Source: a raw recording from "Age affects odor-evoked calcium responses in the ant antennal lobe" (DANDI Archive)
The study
The authors image calcium in the antennal lobe of living clonal raider ants (Ooceraea biroi) aged about two weeks (nurse-like) or two months (forager-like), and ask whether odour coding differs with age. Ants received five general odorants, two alarm pheromones or paraffin oil solvent.

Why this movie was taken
It is one recording of many in that collection, not chosen for what it shows. A 61-day-old worker (clonal line B; ie1-DsRed, ObirOrco-QF2, 15xQUAS-GCaMP6s) received 48% 4-methyl-3-heptanone, an alarm pheromone, triggered from 2.4 to 7.4 s. GCaMP6s reports calcium in Orco-positive olfactory sensory axons in the glomeruli. Two-photon, right antennal lobe; up is lateral, right anterior, though the picture may be rotated or mirrored. Top: mean of 4 planes 25-70 µm deep; bottom: 4 planes 85-130 µm deep. Left: fluorescence; right: dF/F against the first 3 volumes (dark grey none, brighter a rise, black a fall). 40 volumes, 1.21 s apart, 0 to 47.18 s; 0.385 µm per pixel. Only 8 of 33 planes are used, so some glomeruli are missed. Planes are aligned in x and y only; depth shifts can cause flicker or mottling, and bleaching slow dimming.

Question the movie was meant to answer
Does calcium in the antennal lobe change around this odour presentation in an older ant, and if so where, when and for how long?

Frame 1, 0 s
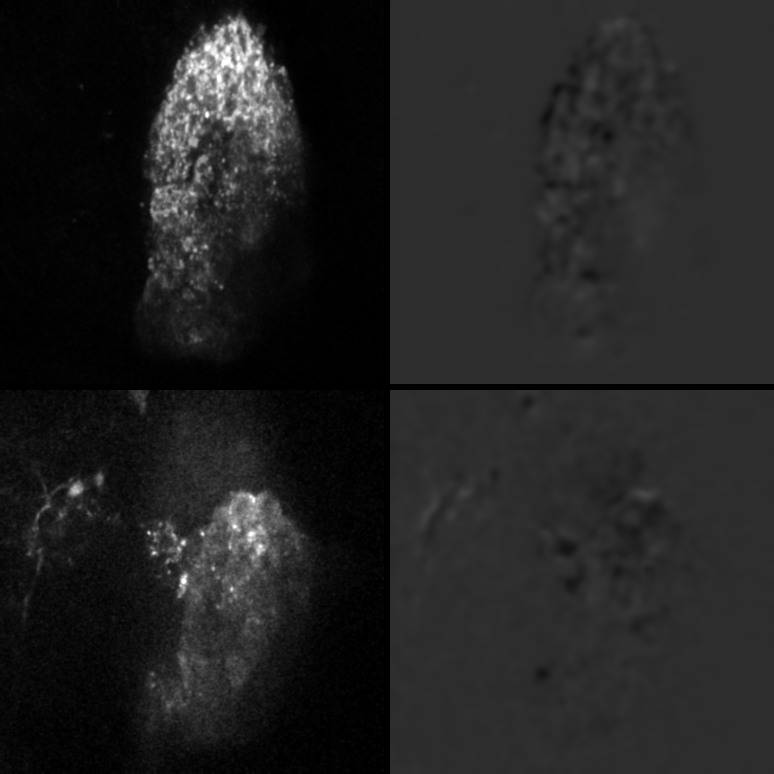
The olfactory sensory neurons are at rest, before the odour trigger. Their cell bodies sit in the antenna, and their axons end in the antennal lobe, in neuropil knots called glomeruli. In insects, neurons sharing a receptor generally converge on the same glomerulus, so an odour is read out as a set of active glomeruli; clonal raider ants have about 500. Orco is the co-receptor that odorant receptors need to form ion channels. When an odorant opens them, spikes reach the axon terminals, calcium enters to drive transmitter release, and GCaMP6s brightens.

The experiment asks whether an alarm pheromone recruits particular glomeruli in an old, forager-like ant. Earlier work in this species found that alarm pheromones activate few glomeruli, so a local response is plausible.

GCaMP6s-filled axons pack the superficial lobe densely, while the deeper lobe is dimmer with scattered bright points, partly because light scatters. Resting brightness reflects indicator amount and axon density as well as calcium, so it does not identify active glomeruli. Beaded, branching processes beside the deep lobe are probably other labelled neurons. The dF/F is near zero with fine mottling, as expected because this volume belongs to the baseline; no glomerulus-shaped rise is evident.

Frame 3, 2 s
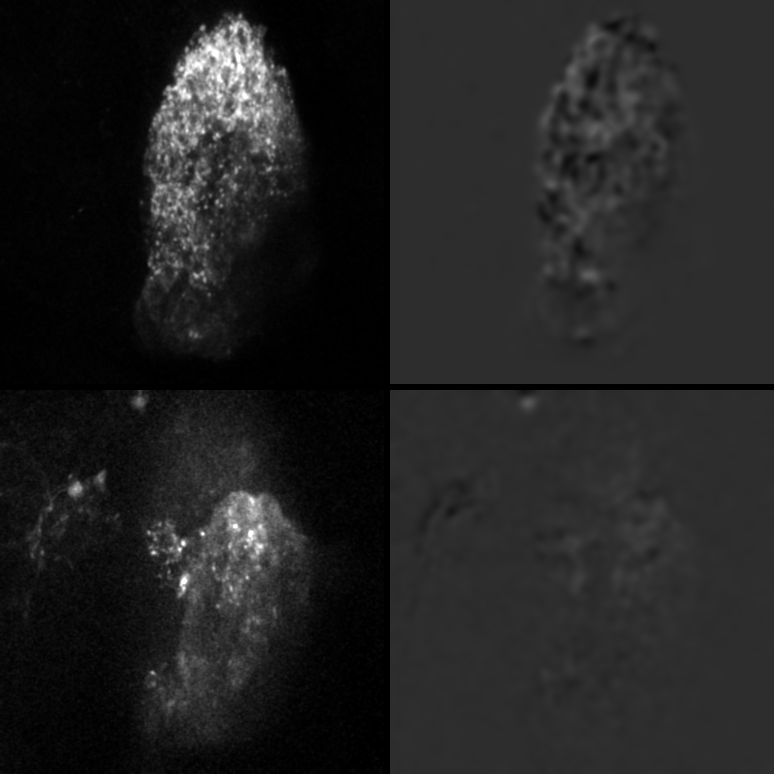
The sensory axons still show no odour response. This third volume coincides with the trigger, so the pheromone has probably had little or no time to reach the antenna, open receptors and load the terminals with calcium.

What changed is probably the brain's position. In the superficial lobe, a curled axon profile present in the first two volumes is no longer visible, the neuropil texture is rearranged and outlines emerge at the lobe's dim end, while a labelled body beyond the deep lobe changes from a wedge to a rounded spot. Different structures coming into the sampled planes would explain this better than calcium. Muscle contraction or haemolymph pumping could shift the brain this way, though neither is visible.

The dF/F agrees: small rises and falls lie side by side without filling a glomerulus. Because this volume also belongs to the baseline, its bright specks partly mirror dark ones in the first two. A real response must exceed this mottling and persist.

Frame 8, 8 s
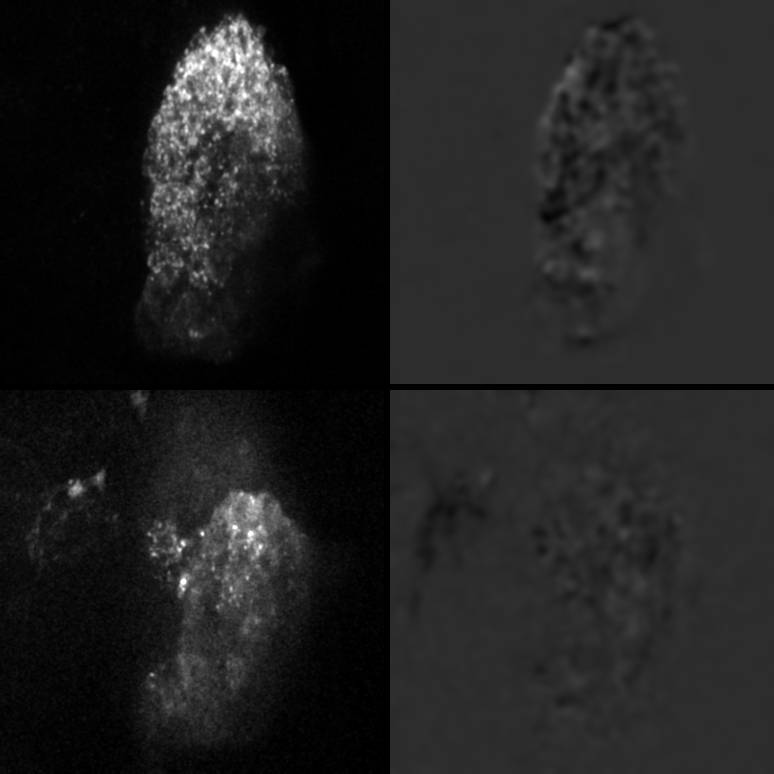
The sensory axons carry the ant through the whole pheromone trigger without a recognisable glomerular response in the sampled planes. The preparation itself can respond: in this ant's recording with 3-hexanone, axons across the deep lobe brighten strongly by 6 s. So 4-methyl-3-heptanone, by contrast, recruits at most a few glomeruli here, or has not yet driven them; in other recordings with this pheromone the first focal rise appears anywhere from about 5 to 10 s, so its absence at 8 s is not yet decisive.

The superficial lobe keeps its fine mix of rises and falls, which weakens and returns in a similar arrangement between volumes, as expected from a brain moving in depth. A faint, diffuse rise in the deep lobe, averaging under 4%, builds from 2 to 4 s and is gone by the next volume, too weak and brief to count as a response.

The branching processes beside the deep lobe lose about 40% of their contrast by 8 s, and some fine branches fade while their bright bodies remain. They are probably slipping gradually out of the sampled depth; falling calcium is possible but less likely.

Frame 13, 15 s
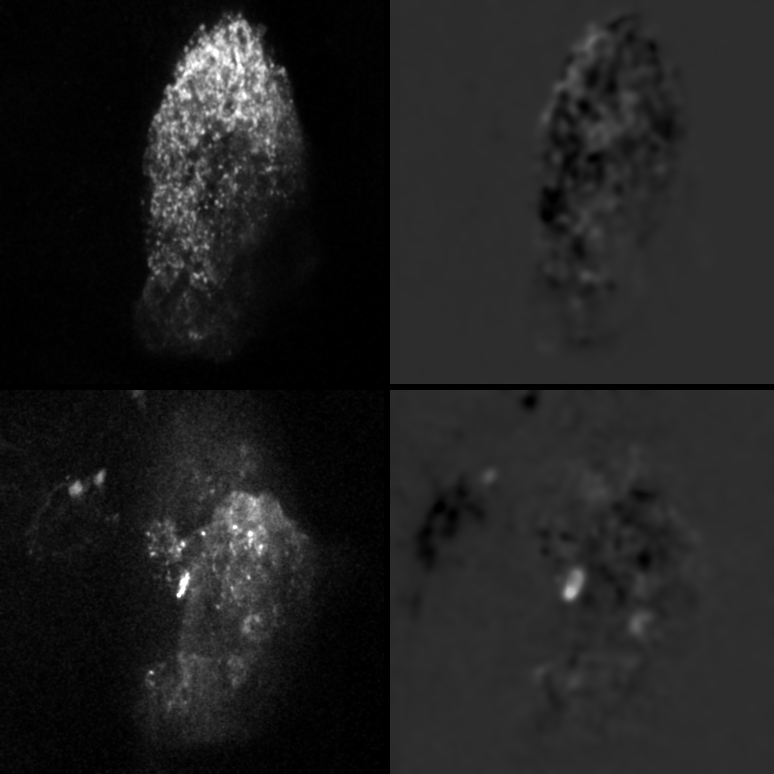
A small ring of sensory axons inside the deep lobe, about 7 µm across and probably the outline of one glomerulus, brightens by about 23% at 10 s, 2 s after the trigger ended, and is the best candidate here for a response to the pheromone. It drops back at 11 s, recovers at 12 s, is weaker at 13 s and reaches 22% again at 15 s. GCaMP6s would not usually clear and recover that fast, so depth movement probably carries the glomerulus in and out of the sampled planes. Movement alone explains the bright volumes less well: compared with the earlier volumes that look most alike around it, the ring is about 20 to 35% brighter at 10, 12 and 15 s. In this ant's other recording with the same pheromone, a ring at the same place rises at about 10 s, almost steadily, which makes a calcium response probable.

A narrow, rod-like profile at the lobe's edge, beside the beaded cluster, becomes the strongest rise so far. Already bright at rest, it is faintly raised at 10 s, not at 11 s, then climbs from 12 to 15 s. Its slim shape fits an axon bundle or neurite better than a glomerulus. The other pheromone recording shows no comparable early rise there, so a bright process moving into the planes is likelier than a delayed odour response. The neighbouring branches keep fading while their bodies persist, supporting a lasting drift.

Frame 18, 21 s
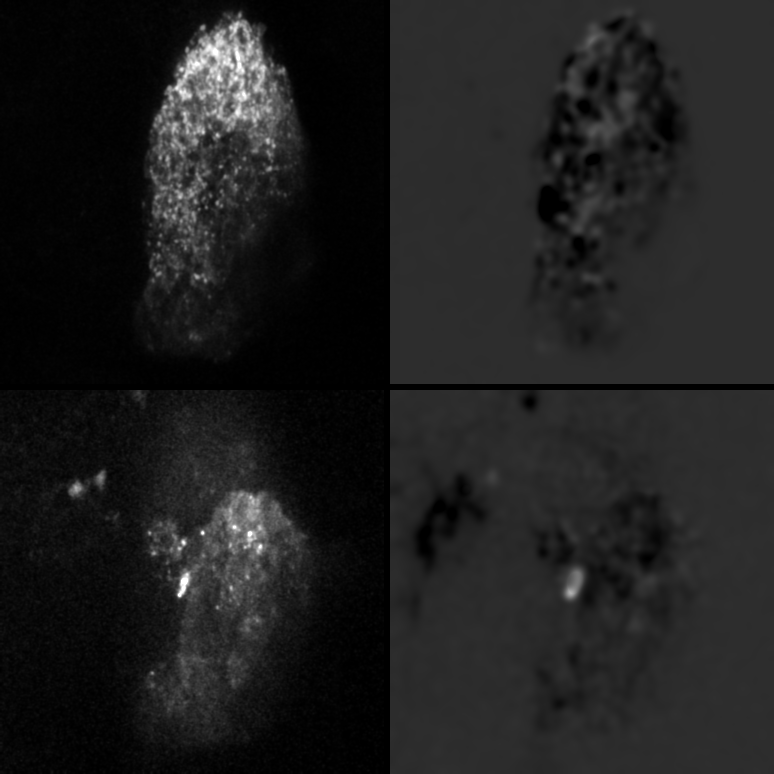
The ring-shaped glomerulus in the deep lobe still brightens, but only in some volumes: it is absent at 16 s, back near 21% at 17 s, absent at 18 s and weak at 19 and 21 s. Volumes without it also differ in the surrounding lobe, so depth movement probably hides it while the axons' calcium stays raised. The same ring stays bright through these seconds in this ant's other pheromone recording, where the brain is steadier, although one recording alone could not exclude movement as the whole cause.

In the superficial lobe, the falls deepen at 18 s, ease at 19 s and return at 21 s, largely in the same places. Inhibition of the axon terminals could lower calcium, but GCaMP6s would be unlikely to dim and recover so fast across so many spots. A patch along one margin behaves differently: it has darkened progressively since about 4 s and is now down by a quarter or more, as a structure drifting steadily out of the planes would be.

The rod-like profile stops climbing and stays elevated, slightly weaker than at 15 s. A lasting shift in brain position could hold this process in the sampled planes, as the still-fading branches suggest, but a slow calcium rise in one neurite remains possible.

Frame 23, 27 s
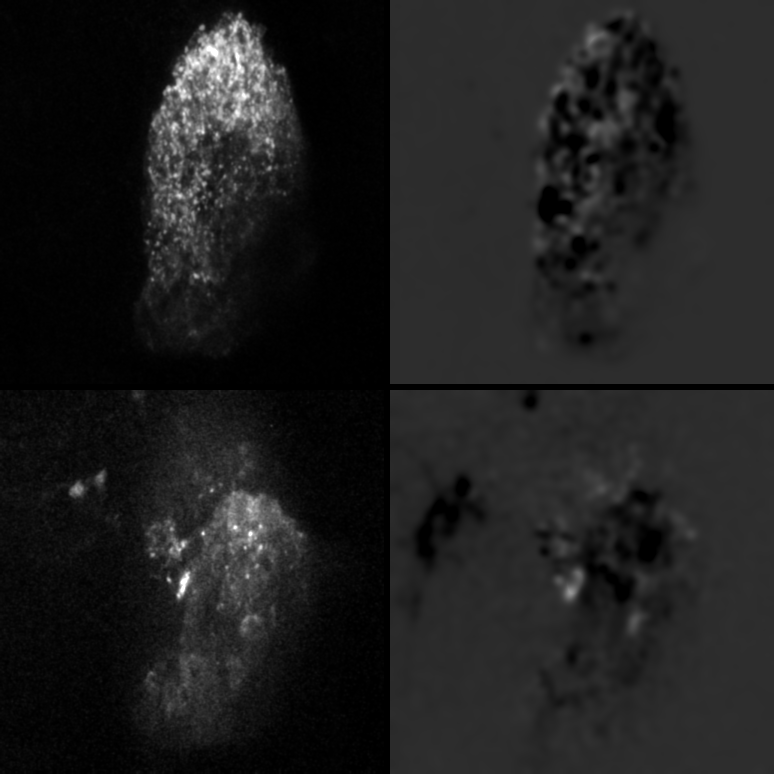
The deep antennal lobe switches between two recurring states as the brain moves in depth, and the probable pheromone-responsive glomerulus shows up in one of them. At 22 s several structures change together: the ring-shaped profile reappears, a faint rise spreads beyond the lobe's tip, falls deepen within the lobe, and the rod gains a ragged neighbour. These features weaken somewhat at 23 to 24 s, largely disappear at 25 s, and return at 27 s in nearly the same places. Calcium in separate axon groups would be unlikely to rise and fall in such step.

Movement therefore explains when the ring is visible, but probably not all of its brightness. When visible it is still about a third brighter, relative to its surroundings, than in the most similar volumes before or during the trigger. Its peaks have slipped from about 23% at 10 s to 15% at 22 s and 11% at 27 s, in step with the dimming around it, so the axons' calcium is probably still raised.

The rod-like profile stays elevated in both states, so a slow calcium rise there is not excluded, but its changing outline shows that movement contributes. The neighbouring branches remain dim, and the superficial falls vary in depth while largely keeping their positions.

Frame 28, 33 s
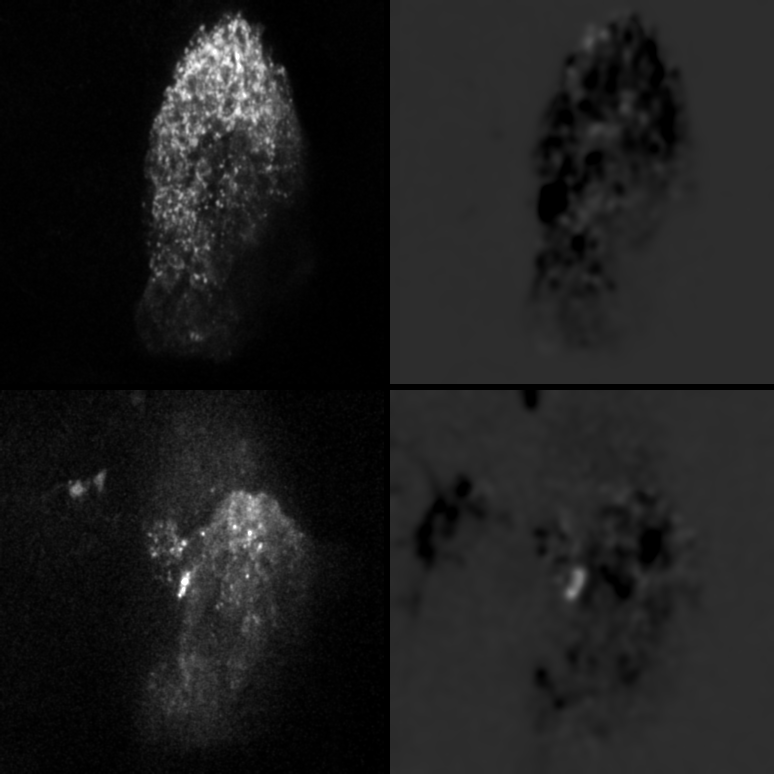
The probable pheromone response fades: the ring-shaped glomerulus drops to about 3% at 28 s, is below its starting level by 29 s and does not clearly return. The rise beyond the deep lobe's tip and the rod's ragged neighbour fade with it, so the brain has at least settled into the state that hides the ring. Calcium in these axons may also be clearing; in this ant's other pheromone recording the same ring is declining slowly at this time but is still raised. The two causes cannot be separated here.

The superficial lobe dims as a whole, its mean fall growing from about 9% at 27 s to 15% at 33 s. Its spotted pattern blurs until 29 s, then sharpens by 33 s in largely the same places, while small rises stay scarce. The steady loss fits bleaching, which the ant's other recordings also show; the changing sharpness fits movement. The patch at the margin stays dark throughout, so that structure has probably left the sampled planes.

The rod-like profile remains elevated, now for about 20 s. A single brief calcium pulse would probably have decayed by now, so this needs either sustained activity in a neurite or, more probably, a lasting displacement, as the still-dim branches suggest.

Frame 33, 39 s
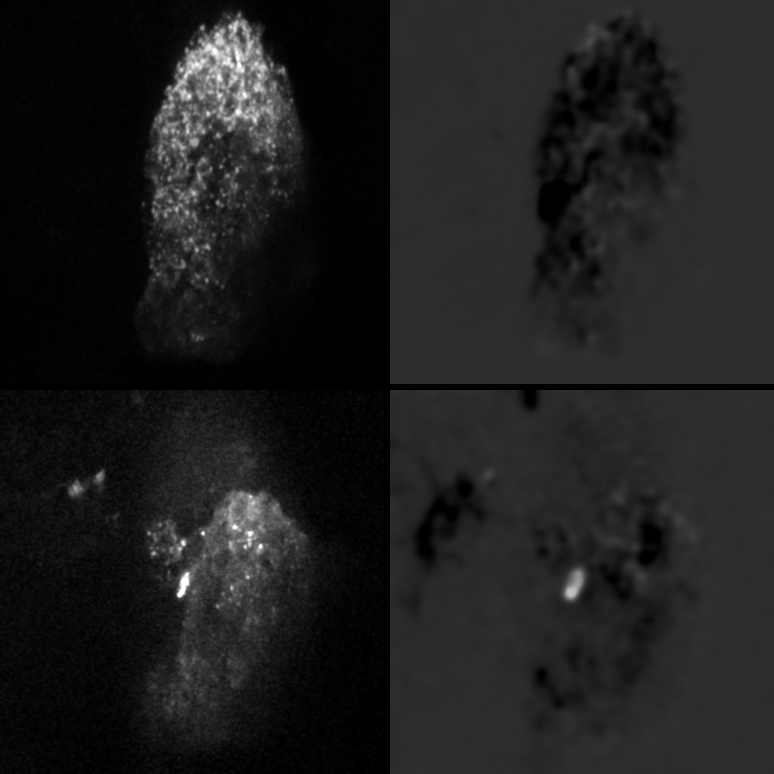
The sensory axons show no new glomerular rise about 31 s after the trigger ended, but the rod-like profile at the deep lobe's edge strengthens again. It changes little from 33 to 35 s, climbs at 36 to 38 s and stays high through 39 s, filling out from a curved, uneven streak into a solid rod.

The lobe changes at the same step. At 36 s the site of the ring-shaped glomerulus darkens abruptly, from about 2% to 14% below its starting level, and the superficial lobe's sharply spotted falls become softer and more continuous; by 39 s a dark, winding streak joins the patch at the margin. A shared change in unrelated structures, one brightening as others dim, suggests that the brain has shifted again, probably bringing more of the bright process into the sampled planes and taking the ring further out. A renewed calcium rise in that neurite is still possible, but it would be far too late for a direct response to a 5 s odour pulse.

The branches beside the deep lobe stay dim, so whatever displaced them has not reversed.

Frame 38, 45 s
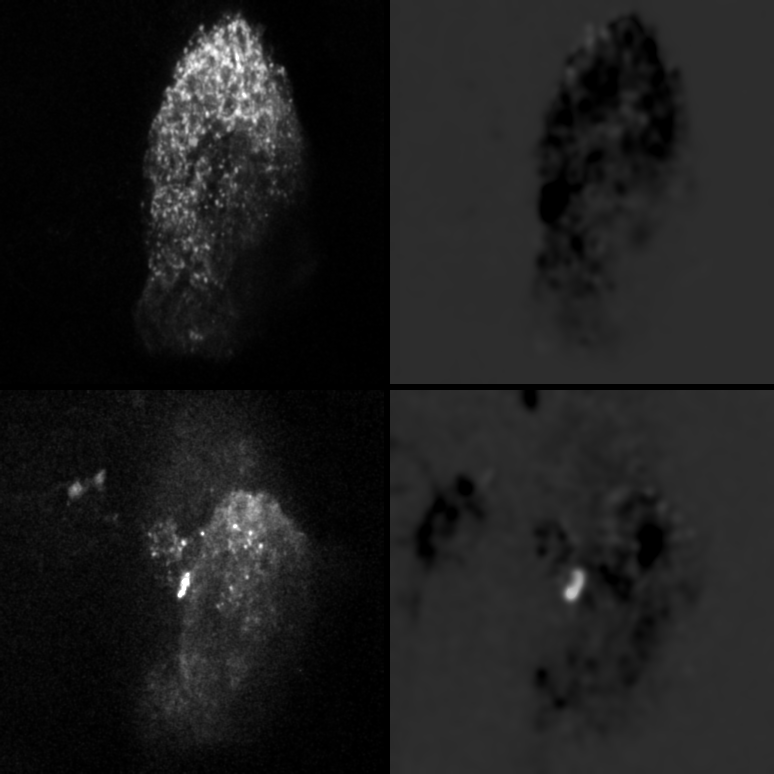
The sensory axons show no glomerular rise in this stretch, about 37 s after the trigger ended, and the site of the ring-shaped glomerulus stays darker than at the start. The superficial lobe briefly returns to its sharply spotted state at 41 s, with small rises between dark spots, then by 42 s regains the softer falls and winding streak. A one-volume swing, reversed across so many axon terminals, again fits the brain rocking in depth better than GCaMP6s kinetics. The lobe as a whole is now about 16% dimmer than at the start, mostly a slow loss that fits bleaching.

The rod-like profile remains strongly elevated, now for about 30 s, and shows no comparably large swing at 41 s, so this rocking does not carry it out of the planes. Lasting displacement still seems likeliest, with the neighbouring branches still dim, but sustained calcium in one neurite cannot be excluded. Neither would be a clear, odour-timed glomerular response.

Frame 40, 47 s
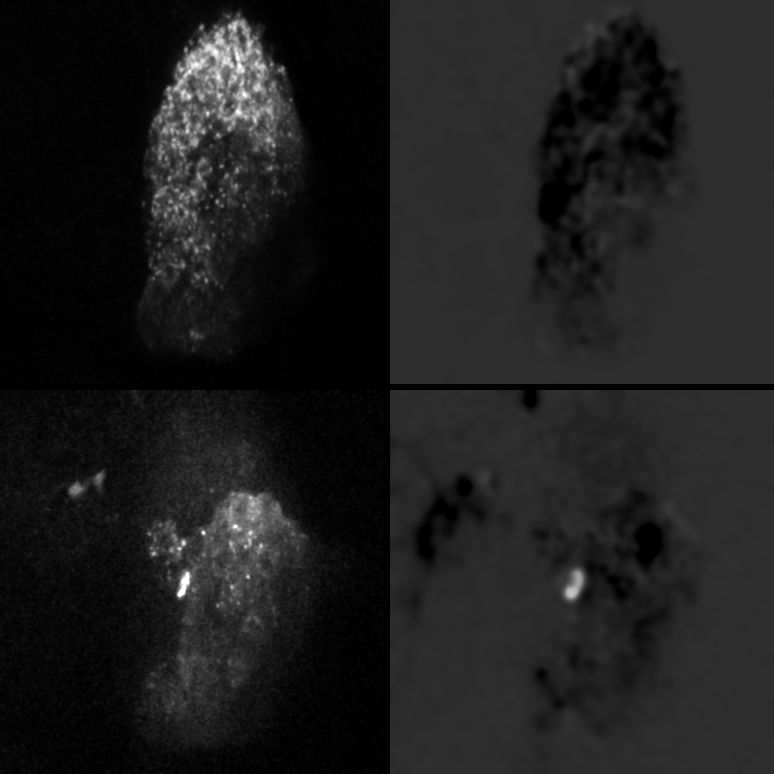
The sensory axons finish the recording quiet, about 40 s after the trigger ended. The superficial lobe repeats its 41 s swing: at 46 s small rises appear between sharply bounded falls, and by 47 s the softer falls return in nearly the same places. GCaMP6s in many separate terminals would be unlikely to rise and clear together within one volume, so this is probably another rocking of the brain in depth.

The rod-like profile barely changes through that swing and stays elevated, now for over 30 s. The branches beside the deep lobe and the dark patches at the margins of both lobe levels do not recover, so a lasting displacement still seems likeliest, though sustained calcium in one neurite remains possible.

For this ant, then, the sampled planes show one probable odour response: the ring-shaped glomerulus in the deep lobe, raised from about 10 to 27 s and repeatedly interrupted by movement. It would fit a sparse code for alarm pheromone, with most axons unrecruited, but from this recording alone it would not be secure. Other small or unsampled responses could be missed, and one recording cannot show whether age alters odour coding.

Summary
Odorant receptors with Orco open ion channels in antennal sensory neurons. Spikes then bring calcium into their axon terminals in antennal lobe glomeruli, where GCaMP6s reports it. The axons showed no recognisable glomerular response through the trigger (2.4 to 7.4 s). At 10 s one ring-shaped profile in the deep lobe, about 7 µm across and probably a single glomerulus, rose by about 23%. It stayed intermittently bright until 27 s and was gone by 29 s. This is probably the ant's response to the pheromone, seen through a moving brain.

Much other change probably came from movement in depth. The ring vanished and returned within single volumes, too fast for GCaMP6s, together with changes elsewhere in the deep lobe. Branches beside the deep lobe faded gradually, losing about 40% of their contrast by 8 s and most of it by 20 s, while their bodies stayed visible. The superficial lobe's mottling repeatedly sharpened and blurred over a steady dimming, about 18% by 47 s in its brightest part, that fits bleaching.

One rod-like profile at the deep lobe's edge climbed from 12 to 15 s, strengthened again at 36 to 38 s, just as the ring's site darkened, and remained elevated at 47 s, from either displacement or sustained calcium.

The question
Probably yes, but sparsely. The one calcium change likely to be odour-driven is in a single deep-lobe glomerulus, first seen at 10 s, about 7 s after odour triggering began, and last clearly seen at 27 s. Movement sets when it is visible, so its true duration is uncertain. Two checks favour a real response: in most of its bright volumes the ring is about 20 to 40% brighter, relative to its surroundings, than in the most similar volumes before or during the trigger; and this ant's other recording with the same pheromone shows a rise of about 20% at the same place, starting at 9 to 10 s and fading over the next 25 s or so. Single focal rises also appear in the deep lobe of two other old ants given this pheromone, though I cannot say they are the same glomerulus. In contrast, 3-hexanone in this ant drives nearly the whole deep lobe, so the preparation was responsive.

The largest lasting rise, in the rod-like profile, began later, lasted to the end and was not reproduced in the repeat, so it fits a direct odour response poorly. Weak responses, or those in the 25 unused planes, could be missed. Odour arrival is not visible, and one ant cannot show an effect of age.

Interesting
1. The alarm pheromone seems to recruit one glomerulus where a general odorant recruits most of the sampled deep lobe. A dedicated channel would let a warning signal stand out from other odours. I am fairly confident of the response because it repeats, but unsure that it is only one glomerulus. Depth-corrected imaging of all planes against a calcium-insensitive label in the same axons, with solvent trials, would test this.

2. The rod-like profile stays bright while its surroundings fluctuate. It could be a neurite with sustained calcium, perhaps from injury or spontaneous activity, but displacement is likelier; my confidence in a calcium origin is low. The same depth-corrected imaging, with no-odour trials, would separate these.

3. Branching processes with bright bodies lie outside the deep lobe. They may be neurons other than antennal sensory neurons that express the transgene, either because they use Orco or through leaky expression. I am fairly sure they are cellular, but unsure of their identity. Orco antibody staining, a QUAS-only control and tracing would test this.

4. Deep-lobe structures change together between recurring states, notably at 22 and 27 s. Muscle contraction or haemolymph pumping could rock the brain. I am fairly confident of movement, not its cause. Faster volumes with simultaneous video of the ant's movements, before and after muscle immobilisation, would test it.

